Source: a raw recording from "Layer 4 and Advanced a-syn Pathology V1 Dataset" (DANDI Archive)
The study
Alpha-synuclein preformed fibrils, which seed Lewy-like aggregates, were injected into mouse primary visual cortex (V1). Neuronal calcium was then imaged in vivo to follow layer 4 activity 3-6 months later and, in another mouse line, activity at an advanced stage of pathology.

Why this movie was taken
It is one of many runs, with visual stimulation or of spontaneous activity, and was not chosen for what it shows. It shows V1 of live Scnn1a-Cre:GCaMP8s mouse 1095, 5 months after injection; the file does not say whether fibrils or control. GCaMP8s, mainly in layer 4 excitatory neurons, brightens when they fire; it does not label aggregates. "DG" is read as drifting gratings; stimulus times are not stored. Left: two-photon fluorescence, fixed contrast. Right: dF/F in the same field against each pixel's 30th percentile in this clip, black 0% to white +128%; fine speckle is noise, embossed edges are motion. Raw frames 501-1100 of 1500 (10 Hz), 4 averaged per frame: 150 frames, 0.4 s apart, 0-59.6 s. Averaging blurs fast events. Frames were rigidly aligned and smoothed; bleaching was not corrected. Spatial scale is unknown.

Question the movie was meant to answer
Which labelled neurons change in brightness during a visual stimulation run, when, and how are any changes distributed across cells and time?

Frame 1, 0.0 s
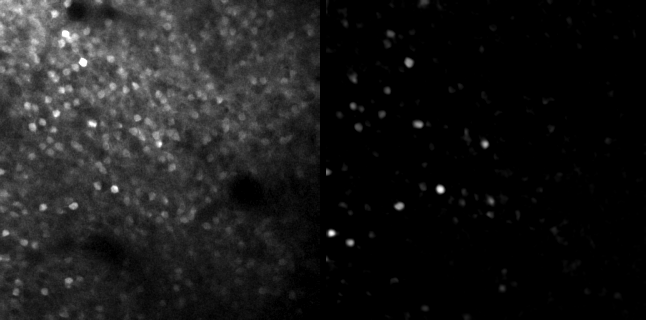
This is primary visual cortex in a live mouse, where layer 4 excitatory neurons receive visual input from the thalamus and pass it to other cortical layers. When one of these neurons fires, voltage-gated channels admit calcium, which binds GCaMP8s and brightens the cell body; the signal then decays as calcium is cleared. In mouse V1, many neurons prefer particular grating orientations or directions, so a grating typically recruits only part of the population. The wider study asks whether seeded alpha-synuclein aggregation alters this activity, but this animal's treatment is unknown and aggregates are unlabelled.

At the start, activity is sparse. Scores of labelled somata crowd the tissue, yet only about a dozen or so stand clearly above their own baselines, the strongest a single neuron near the centre of the close-up's lower edge. Their compact, soma-sized signals fit calcium in individual cells better than tissue motion. Active neurons lie scattered among quiet neighbours, mostly on the more brightly labelled side; weaker signal elsewhere could hide responses. Some bright somata show little dF/F, so their brightness probably reflects indicator level or resting calcium. The dark, cell-free gaps are probably blood vessels. One frame cannot separate a grating response from spontaneous firing.

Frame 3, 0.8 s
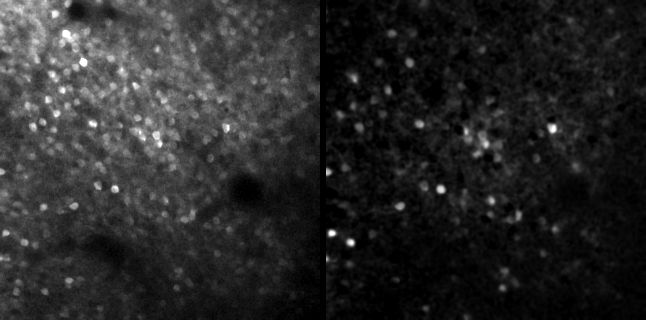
A local group of layer 4 neurons has begun firing together. About half a dozen neighbouring somata in the middle of the field rise above baseline, and a neuron off to one side, toward the large vessel, climbs from barely detectable to one of the strongest signals in under a second. Several neurons active at the start stay bright, so the new activity adds to theirs.

The tissue between somata also brightens, faintly at 0.4 s and widely by 0.8 s. This neuropil signal probably pools calcium in dendrites and local axons of labelled neurons with blurred light from out-of-focus cells, and suggests broad, shared drive. Many somata stay dark within it, as if only some cells reach firing threshold, though slight movement could deepen dark spots beside bright cells. Grating onset fits, but so would a change in arousal or a spontaneous event; without stimulus times, repetition would be the better test.

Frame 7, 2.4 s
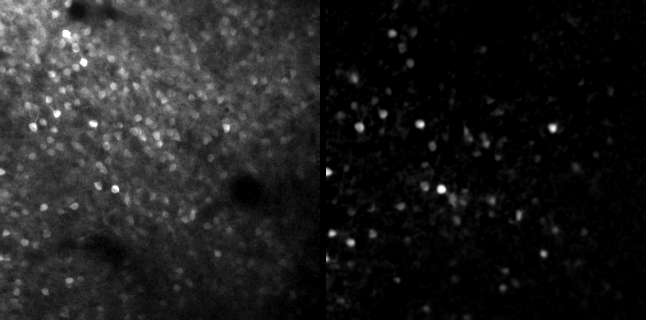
The shared drive subsides while individual layer 4 neurons keep firing in a changing mix. Neuropil stays raised to about 2.0 s, weakening, then falls across nearly the whole field by 2.4 s. Such a synchronous drop suggests that common input ended, though a small focus shift could add to it. The central group dims more gradually, leaving only faint somata.

The neuron toward the large vessel stays strong to 2.0 s and only slightly weakens by 2.4 s. GCaMP8s signals from brief firing typically fade within about a second, so this cell probably kept spiking.

Other neurons follow their own timing: one below the vessel brightens from 1.6 s, a small group beside a persistently active neuron appears at 2.0 s, and two on the densely labelled side strengthen by 2.4 s as others fade. Staggered recruitment could reflect a drifting grating crossing different receptive fields, a change of stimulus, or independent spontaneous firing.

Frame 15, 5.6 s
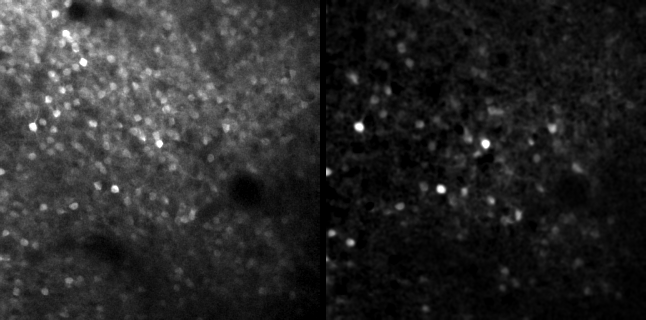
A second wave of shared activity reaches layer 4 after a lull. From 2.8 to 4.4 s most active neurons dim, including the one toward the large vessel and the persistently active cell below the central group, as if their drive weakened. Some firing stays independent: one neuron on the densely labelled side climbs to near its peak around 3.2 s, in the lull, and two others brighten around 3.6-4.0 s.

Neuropil rises again across much of the tissue at 4.8 s and is strong by 5.6 s. Light over the vessel lumen brightens only about half as much as the tissue around it, which favours calcium in tissue over a uniform brightness artefact, though focus shift could contribute. One neuron in the central group jumps from faint to among the strongest, while most neighbours respond weakly. The persistent cell and the lull-active neuron on the densely labelled side recover strongly.

This wave starts about 4.0 s after the first but recruits a different mix. A new grating direction could do that by exciting differently tuned cells; recurring arousal or spontaneous events remain possible, and two waves cannot establish a rhythm.

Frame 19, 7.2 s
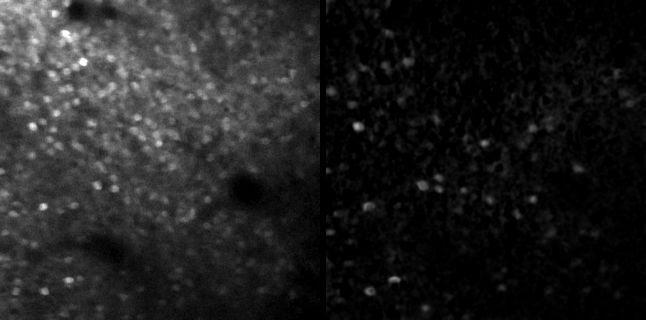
Layer 4's second shared wave ends, and its strongest neurons wind down at different rates. Neuropil stays raised through 6.0 s, weakens patchily, and is largely gone by 7.2 s. This wave lasts roughly 2 s, much like the first. The match fits timed grating presentations a little better than irregular arousal, but two examples are weak evidence. Embossed cell edges from 6.4 s onward show tissue movement, which may exaggerate the final drop.

The persistent cell and the bright neuron on the densely labelled side fade steadily from 6.0 s. A thin process on the latter, probably a dendrite, also showed raised calcium at 5.6-6.0 s. The central neuron holds strong to 6.8 s before falling sharply, so it probably kept spiking longer.

As the persistent cell fades, its immediate neighbour rises and overtakes it by 6.8 s. Such adjacent cells with different timing could be tuned to different grating features or phases, or be firing independently.

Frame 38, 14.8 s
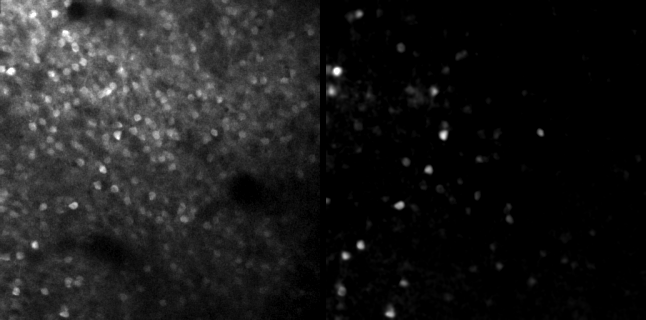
Layer 4 now completes two more shared waves, making regularly timed visual drive more likely. Neuropil calcium builds from about 8.8 s, peaks near 10.0 s and falls by 11.2 s; it rises again by 13.6 s, at first mainly away from the densely labelled side, and is gone by 14.8 s. Four waves roughly 4 s apart fit repeated gratings better than irregular arousal, though tissue movement probably adds to the texture and a slow internal rhythm remains possible.

Each wave again recruits a different mix. A central neuron peaks with the third and then fades. Two others nearby surge with the fourth, one from almost nothing, as if tuned to different gratings.

Other cells ignore or lag this timing. Two neurons at the edge of the densely labelled side are bright by 8.4 s; the stronger stays high throughout, suggesting sustained firing, though a focus shift may contribute. Another neuron peaks late in the third wave, around 10.0-10.8 s, outlasts it to 11.2 s, and peaks again at 14.4 s as the fourth wave ends, so its drive may be delayed.

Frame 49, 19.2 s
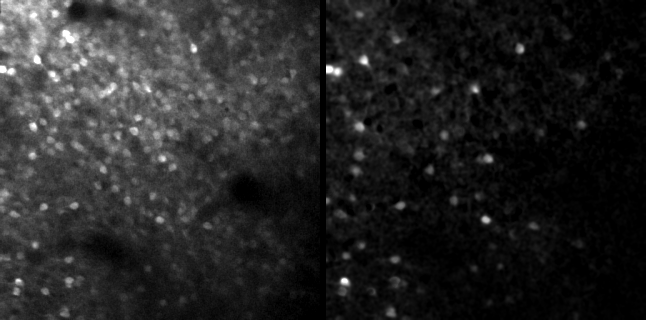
Layer 4 exchanges one active set of neurons for another, with two rises in shared activity instead of one. Neuropil and many somata are low at 15.2-15.6 s, and neuropil then rises at 16.4-16.8 s before dropping by 17.2 s. Counting from the first waves at 0.8 and 4.8 s, the next was due near 16.8 s, so this brief rise fits a fifth timed grating, though the fourth wave came late and left only a short gap. During it, a central neuron re-brightens and its touching neighbour joins it, then both fade by 19.2 s.

Neuropil rises again at 18.0-18.4 s, off that schedule. Somata blur and dark spots appear at 18.4 s, so movement or a focus shift probably contributes; brief arousal or a spontaneous event could add to it. By 19.2 s, however, the blur has gone and scattered neurons, including one far from the densely labelled side that was silent just before, have compact, strong signals, as expected from firing by a new group. The long-active cell at the labelled edge stays bright throughout and is now joined by its immediate neighbour.

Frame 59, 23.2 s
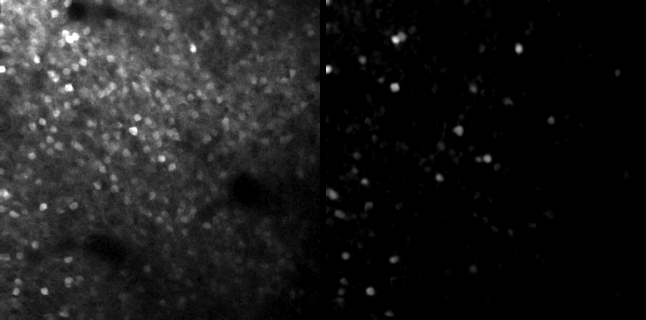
Layer 4 leaves a messy interval of raised activity and enters a sixth shared wave, again changing its active set. Neuropil sinks by 20.4 s, rises unevenly from 20.8 s, is strongest at 21.6-22.4 s and is nearly absent at 23.2 s. This wave begins a little over 4 s after the one at 16.4 s, as timed gratings would predict; the abrupt drop across the whole field may include a focus shift.

Several cells that were bright at 19.2 s fade by 21.2 s, whereas a central neuron beside a touching, weaker partner strengthens at 20.0-21.2 s, across the lull, so it probably kept firing after common drive fell. With the sixth wave, two neurons on the densely labelled side take over: one peaks at 22.4-22.8 s, and the other keeps rising to 23.2 s as neuropil collapses. Such staggering fits different tuning or local recurrent excitation.

The long-active edge cell finally fades from 19.6 s, after about 12 s, so its prolonged brightness was not simply a fixed baseline. Its newly active neighbour outlasts it, staying intense to about 21.6 s before weakening by 23.2 s; the handover between two touching cells points to separate drive.

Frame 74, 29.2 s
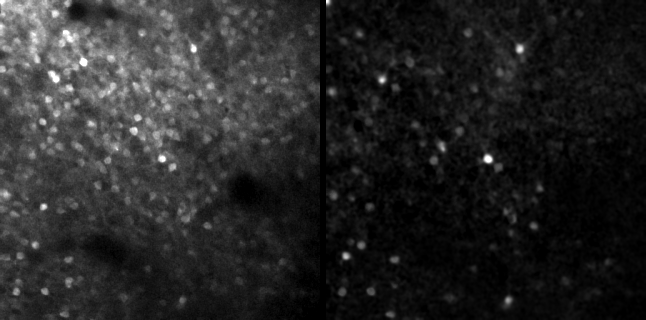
Layer 4 goes through a seventh shared wave, pauses, and begins an eighth, with one central neuron joining both. Neuropil rises by 25.2 s, stays patchily raised to 27.2 s, nearly vanishes at 28.0 s and is back by 28.8-29.2 s. Spacing of about 4 s again fits repeated gratings, loosely, although motion texture at 27.2 s and a possible focus shift at 28.0 s blur the edges.

The central neuron beside a weaker partner strengthens with the seventh wave, dims in the lull and rebounds to the strongest signal at 29.2 s, so it is probably broadly tuned or those stimuli were similar. Its neighbours flicker on weakly at 25.2 s, and another central cell peaks near 26.0 s, then fades. The neuron far from the densely labelled side, active since 19.2 s, stays strong through wave and lull alike, so it probably keeps spiking.

On the densely labelled side, one neuron appears at 27.2 s and is bright through the lull, while its neighbour fades. Such opposite timing argues against focus shift alone and suggests separate drive.

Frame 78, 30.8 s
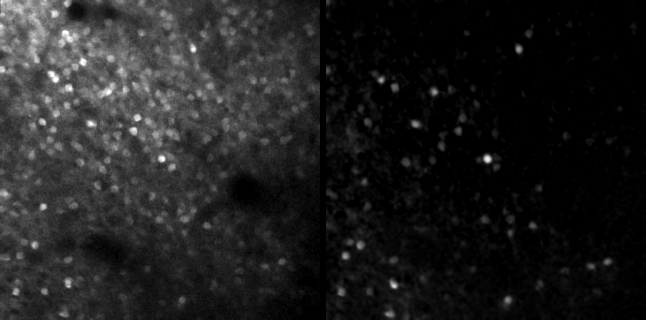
Layer 4's eighth shared wave ends, while firing shifts to another set of neurons. Neuropil is modestly raised to 29.6 s, weakens from 30.0 s and is nearly gone by 30.8 s over the sparsely labelled side, with a faint remnant on the densely labelled side. A duration of roughly 2 s again resembles the earlier waves, although a small tissue shift at 30.8 s may exaggerate the final drop.

The central neuron dims only by about a fifth, so it probably keeps spiking beyond the common drive; its touching partner fades, arguing against a shared artefact. The neuron far from the densely labelled side, still strong at 29.6 s, declines steadily, so about 11 s of activity spanning several waves ends, as if its spiking slowed or stopped.

On the densely labelled side, one bright cell fades after 29.6 s while its immediate neighbour rises by 30.0-30.4 s, and two others strengthen to 30.8 s. A pair far away, in weakly labelled tissue, switches on by 30.0 s and persists. Such late, scattered recruitment could reflect responses to later grating phases or the stimulus ending, or independent firing.

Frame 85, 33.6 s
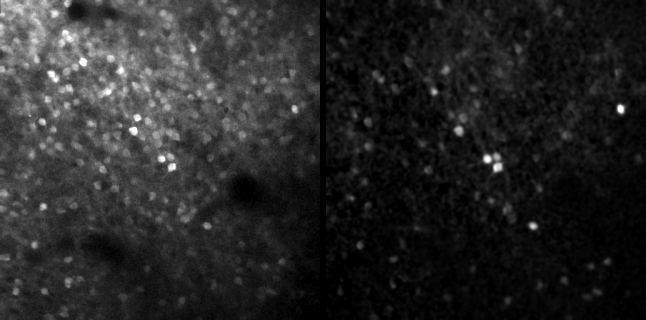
Layer 4 passes through a lull and enters a ninth shared wave, recruiting a compact central trio and one distant neuron. Neuropil is nearly absent at 31.2-31.6 s and clearly raised by 32.4-32.8 s, again about 4 s after the last wave, which supports timed gratings. Tissue movement at 32.0 s obscures the exact onset, and light over the large vessel rises almost as much as in nearby tissue, so part of the rise may be a general brightness or focus change.

The central neuron dims in the lull without going quiet, then rebounds by 33.6 s. One touching neighbour joins by 32.8 s and another surges only at 33.6 s; this stagger argues against light spilling from one cell, and could reflect different preferred grating phases or local excitation. A previously quiet neuron far off in weakly labelled tissue is bright by 32.8 s and among the strongest afterwards, so weak labelling there does not hide every response.

The late scattered group, including the distant pair, mostly fades by 32.8 s, so its firing probably outlasted the eighth wave only briefly.

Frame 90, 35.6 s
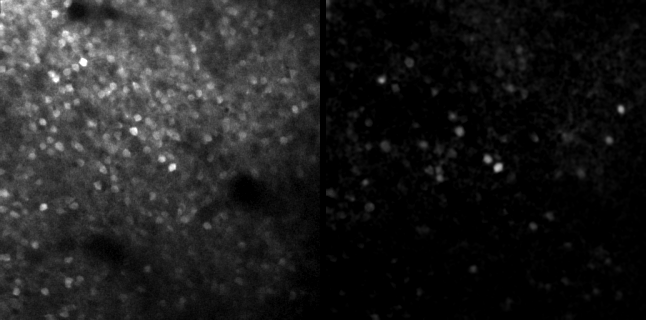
Layer 4's ninth shared wave ends, but the recruited neurons wind down at different rates. Neuropil is raised to 34.0 s and drops by 34.4 s over the sparsely labelled side, leaving a patchy remnant on the densely labelled side that is mostly gone by 35.6 s. This again fits drive lasting about 2 s, although the uneven loss may include a small tilt or focus shift.

The central trio peaks near 34.0 s and then separates. Its weakest member is nearly silent by 35.6 s, another dims steadily, and the third stays the strongest cell in the field. The distant neuron starts weakening after 34.0 s but is still at half its peak at 35.6 s. These slow declines probably reflect continued, slackening spiking rather than calcium clearance alone, and the cell below the vessel fades throughout.

Weak late activity appears elsewhere: a neuron near the distant cell from 34.8 s, a small central cluster from 35.2 s, and one densely labelled cell strengthening to 35.6 s. As after the eighth wave, this could be delayed, stimulus-off or independent firing.

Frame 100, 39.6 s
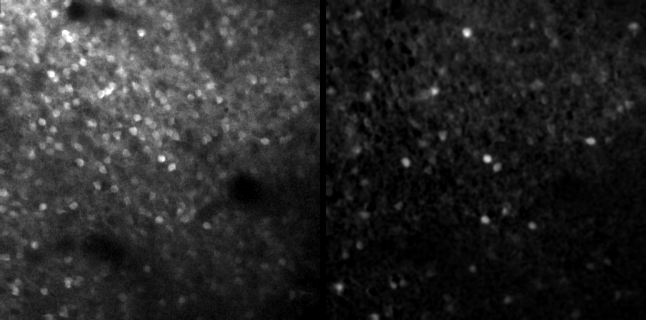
Layer 4 passes through a tenth shared wave and a lull, and begins an eleventh, each phase with its own active neurons. Neuropil rises by 36.4 s, is nearly gone by 37.6 s and returns at 39.6 s. The tenth wave is on schedule for timed gratings. The eleventh may come slightly early, and embossed cell edges show that movement contributes to it.

The tenth wave shifts the balance within the central pair: the weaker neuron surges at 36.8 s and overtakes its fading partner, a dissociation that a focus shift or shared artefact would not easily produce. A neuron in weakly labelled tissue also jumps up at 36.4 s, then fades through the lull.

In that lull, two cells toward the densely labelled side strengthen by 38.4 s. One had been only weakly active during the wave and dimmed first, so a delayed or stimulus-off response is plausible. With the eleventh rise, a neuron near the upper vessels goes from faint to among the strongest, as if this drive suits its tuning.

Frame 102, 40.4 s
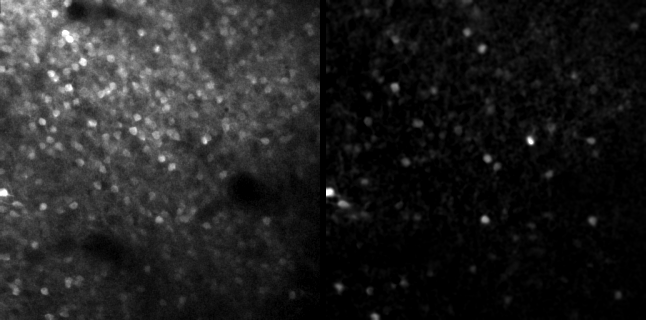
Layer 4 swaps its active neurons within about a second while the eleventh rise in shared activity collapses. Neuropil is still raised at 40.0 s but falls to roughly a third of that height by 40.4 s. That makes this rise shorter than the usual 2 s or so, and since it also came early with movement, I would now count it as a doubtful wave; brief arousal or a focus shift could explain much of it.

The neuron near the upper vessels and the central pair dim, while a cell near that upper neuron appears by 40.0 s and persists. A neuron above the large vessel climbs from faint at 39.6 s through moderate at 40.0 s to one of the strongest at 40.4 s, and a cell at the field's edge surges from near baseline over the same 0.8 s with its neighbour. These compact signals start under the shared rise but keep climbing as neuropil falls, so they probably reflect intense spiking rather than shared brightness. A newly presented grating exciting differently tuned cells, a stimulus-off response or independent bursts could all fit.

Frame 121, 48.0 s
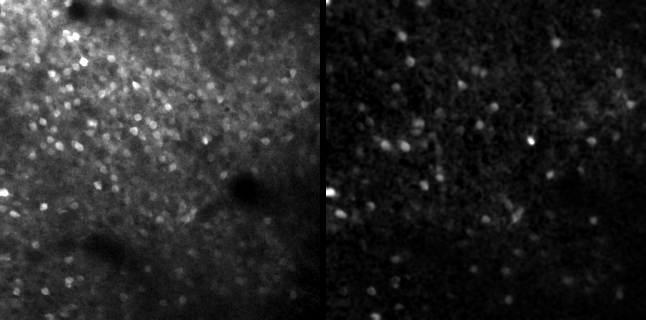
Layer 4 keeps a few neurons active through several changes in shared drive, then recruits a broad new set. The neuron above the large vessel and the cell at the field's edge that surged with it both stay intensely bright for nearly 8 s, probably spiking repeatedly, so a single stimulus-off response no longer explains them well. A partner touching the first joins at 41.6-42.8 s and is gone by 44.0 s. A cell nearer the vessel peaks at 42.0-42.8 s, declines, and brightens again around 45.2 s, as if driven by two successive stimuli. Such persistence alone cannot indicate synuclein pathology.

Neuropil rises at 41.6 s, with movement, nearly vanishes by 44.0 s, and rises from 44.8 s and again by 48.0 s. The first two rises fit the 4 s rhythm, but the last seems early. At 44.0 s nearly all somata dim too, yet the tissue stays in place and in focus, so a real pause in firing is more likely than a focus shift.

On the densely labelled side, one neuron is raised at 42.8 and 46.8 s, as if repeatedly driven with a delay. By 48.0 s many scattered neurons are active, including an adjacent pair there, suggesting that broad drive has reached a differently tuned group.

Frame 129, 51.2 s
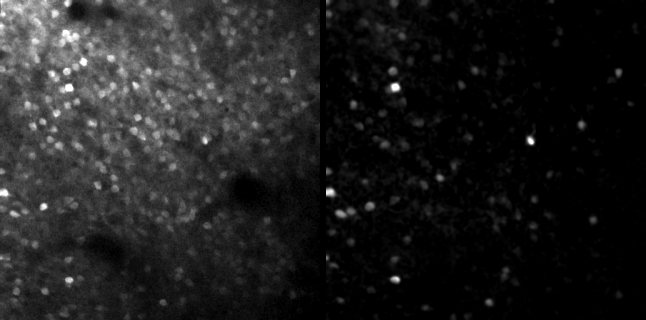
Layer 4's broad wave ends after about 3 s, while its neurons hand over activity in sequence. Neuropil stays raised to 50.0 s, when movement adds texture, weakens by 50.8 s and is nearly gone by 51.2 s over the sparsely labelled side. It began early and lasted longer than most earlier waves, but it ended about when a strictly timed one would, so a spontaneous or arousal-driven rise may have run into a grating response.

The adjacent pair on the densely labelled side fades, while another neuron there emerges at 48.4 s, is intense by 49.2 s and stays so, probably through sustained spiking beyond the shared drive. Across the field, one edge cell peaks near 49.2 s as its neighbour rises to 50.0-50.8 s; two cells nearer the large vessel exchange similarly. Different preferred grating phases or independent firing could explain this.

A distant neuron below the densely labelled region strengthens by 51.2 s, during the collapse, suggesting delayed or separate drive. The neuron above the large vessel and the long-active cell at the opposite edge remain intense after nearly 11 s, so one stimulus is unlikely to explain either.

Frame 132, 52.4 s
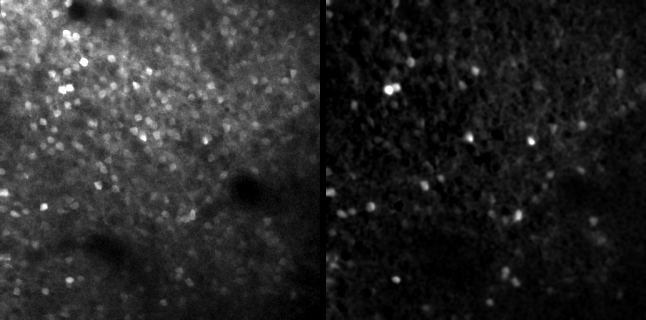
Layer 4 leaves its lull and enters another shared wave with a partly new set of neurons. Neuropil stays almost silent at 51.6 s, then rises across much of the field at 52.0-52.4 s; light over the large vessel's lumen rises too, but little more than half as much. This comes about 4 s after the last wave began and within a second of the schedule set by the first waves, so timed gratings fit again and the early start near 48 s did not reset the cycle. Dark spots around somata on the densely labelled side suggest that movement or focus shift adds to the rise.

There, a neuron touching the sustained cell surges by 52.0 s and overtakes it as it weakens; both remain distinct, so this is not one cell displaced. A central neuron and another on the near side of the large vessel climb from faint to strong by 52.4 s, as if this stimulus better matches their tuning.

The edge cells fade, including the one bright since 40.0 s, probably as their earlier drive ends. The neuron above the large vessel barely changes through lull and wave, suggesting sustained firing largely independent of common input.

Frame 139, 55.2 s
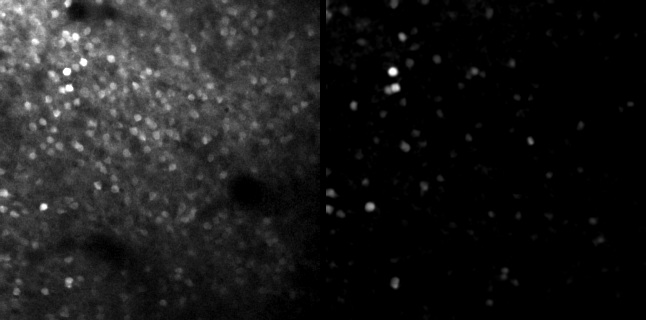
Layer 4's latest shared wave ends, and its strongest activity passes to cells on the densely labelled side. Neuropil stays raised to 53.6 s, fades unevenly from 54.0 s, clears first toward the large vessel's side, and is nearly gone everywhere by 55.2 s. At nearly 3 s, this is longer than most earlier waves, so the drive may outlast a single response, and a focus shift may sharpen the final drop.

Late in the wave, a neuron at the far edge flares at 53.2 s, with a faint process, perhaps a dendrite, and is fading by 54.4 s, as after a brief burst. The central neuron also dims. The neuron above the large vessel holds strong to 54.4 s and then falls by more than half in 0.8 s, after about 14 s. Such a quick fall means that it still clears calcium promptly, so its long brightness was probably sustained spiking, not calcium overload.

Beside the touching pair, one of which is fading, another neuron appears by 54.4 s and is the strongest by 55.2 s, while a second cell on that side also strengthens. Their rise against falling neuropil suggests delayed, stimulus-off or independent firing.

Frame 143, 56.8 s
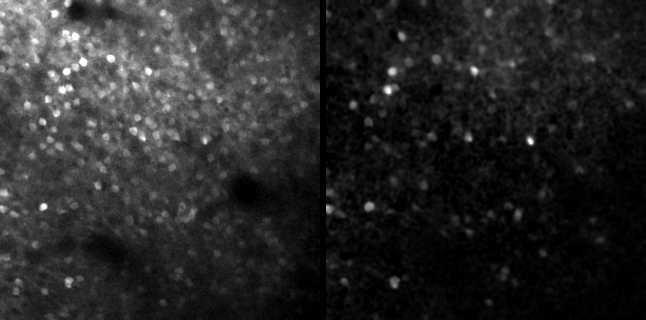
Layer 4 rests for about a second, then enters another shared wave led by the same neuron above the large vessel that had just ended its 14 s of activity. Neuropil is almost silent through 56.0 s, begins to rise at 56.4 s, mainly away from the densely labelled side, and spreads by 56.8 s. This onset, about 4.4 s after the last, again fits timed gratings, although speckled dark spots suggest that movement or focus shift contributes.

The leading neuron is only weakly bright in the lull, then returns within 0.4 s to the strongest signal in the field at 56.4 s, so it had paused rather than stopped and can follow the shared drive. A second neuron surges only at 56.8 s, as another rises moderately. This stagger suggests differing tuning, phase preference or response delay.

On the densely labelled side, the neuron that appeared late in the last wave holds to 56.0 s, dips as the new wave starts and partly recovers by 56.8 s, so it may have both delayed and wave-locked drive. In the touching pair, the dimmer cell jumps up at 56.8 s and overtakes its partner, as if the two receive different drive.

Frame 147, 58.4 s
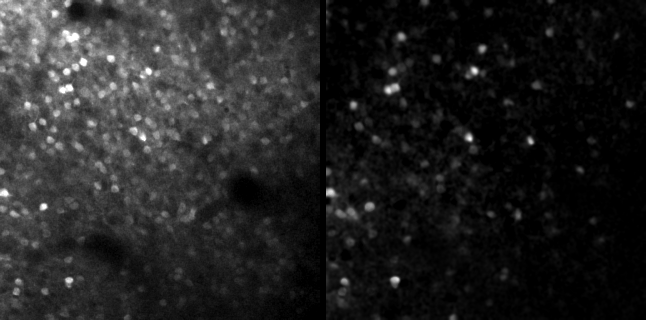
Layer 4's latest shared wave peaks and ends, while its neurons join in sequence and outlast it. Neuropil is highest at 57.2-57.6 s, the strongest shared rise of the clip so far, weakens at 58.0 s and is mostly gone by 58.4 s, except for a patchy remnant toward the densely labelled side. Counted from 56.4 s, this again fits drive lasting about 2 s, although dark spots around somata near the peak suggest that movement or focus shift exaggerates it.

The leading neuron above the large vessel dims slowly from 57.2 s. The second holds near its peak to 57.6 s, when a touching partner and another nearby neuron appear. A central cell climbs by 57.2 s and stays strong as neuropil falls, so it probably keeps spiking. This order could reflect different preferred grating phases or local excitation.

In the densely labelled touching pair, the dimmer partner rejoins by 57.6 s and nearly matches its neighbour by 58.4 s. The cell at the field's edge that had been bright from 40.0 to about 52 s strengthens again late, suggesting delayed, stimulus-off or independent firing.

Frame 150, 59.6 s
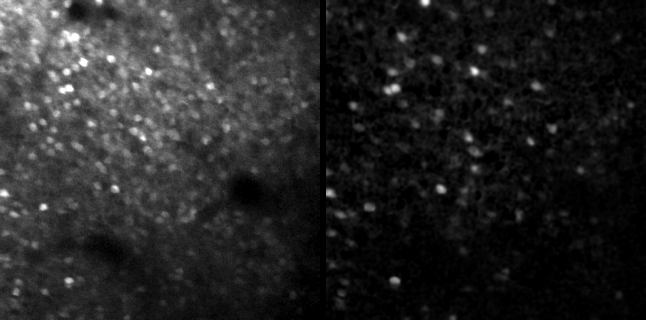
Layer 4 is between clear shared waves as the clip ends, and individual neurons are still handing over activity. Neuropil does not sink to the level of earlier lulls: it stays slightly raised and fluctuates, with patchy rises at 58.8 and 59.6 s. Blur and embossed texture at 59.6 s point to movement, so I would not call this a new wave, which by the rough 4 s spacing would be due just after the clip.

The cell below the central group that was persistently active in the first seconds climbs again, from faint at 58.4 s to strong by 59.6 s, while a bright central cell nearby fades. Another soma emerges near that fading cell at 59.2 s, and a neuron at the field's edge flares only at 59.6 s. The touching pair on the densely labelled side stays bright, so it probably keeps spiking. These opposite changes favour delayed, stimulus-off or independent firing over focus shift.

Across the minute, shared drive recurred roughly, not strictly, every 4 s with shifting, scattered neurons. That fits gratings, but tuning and any synuclein effect remain untested here.

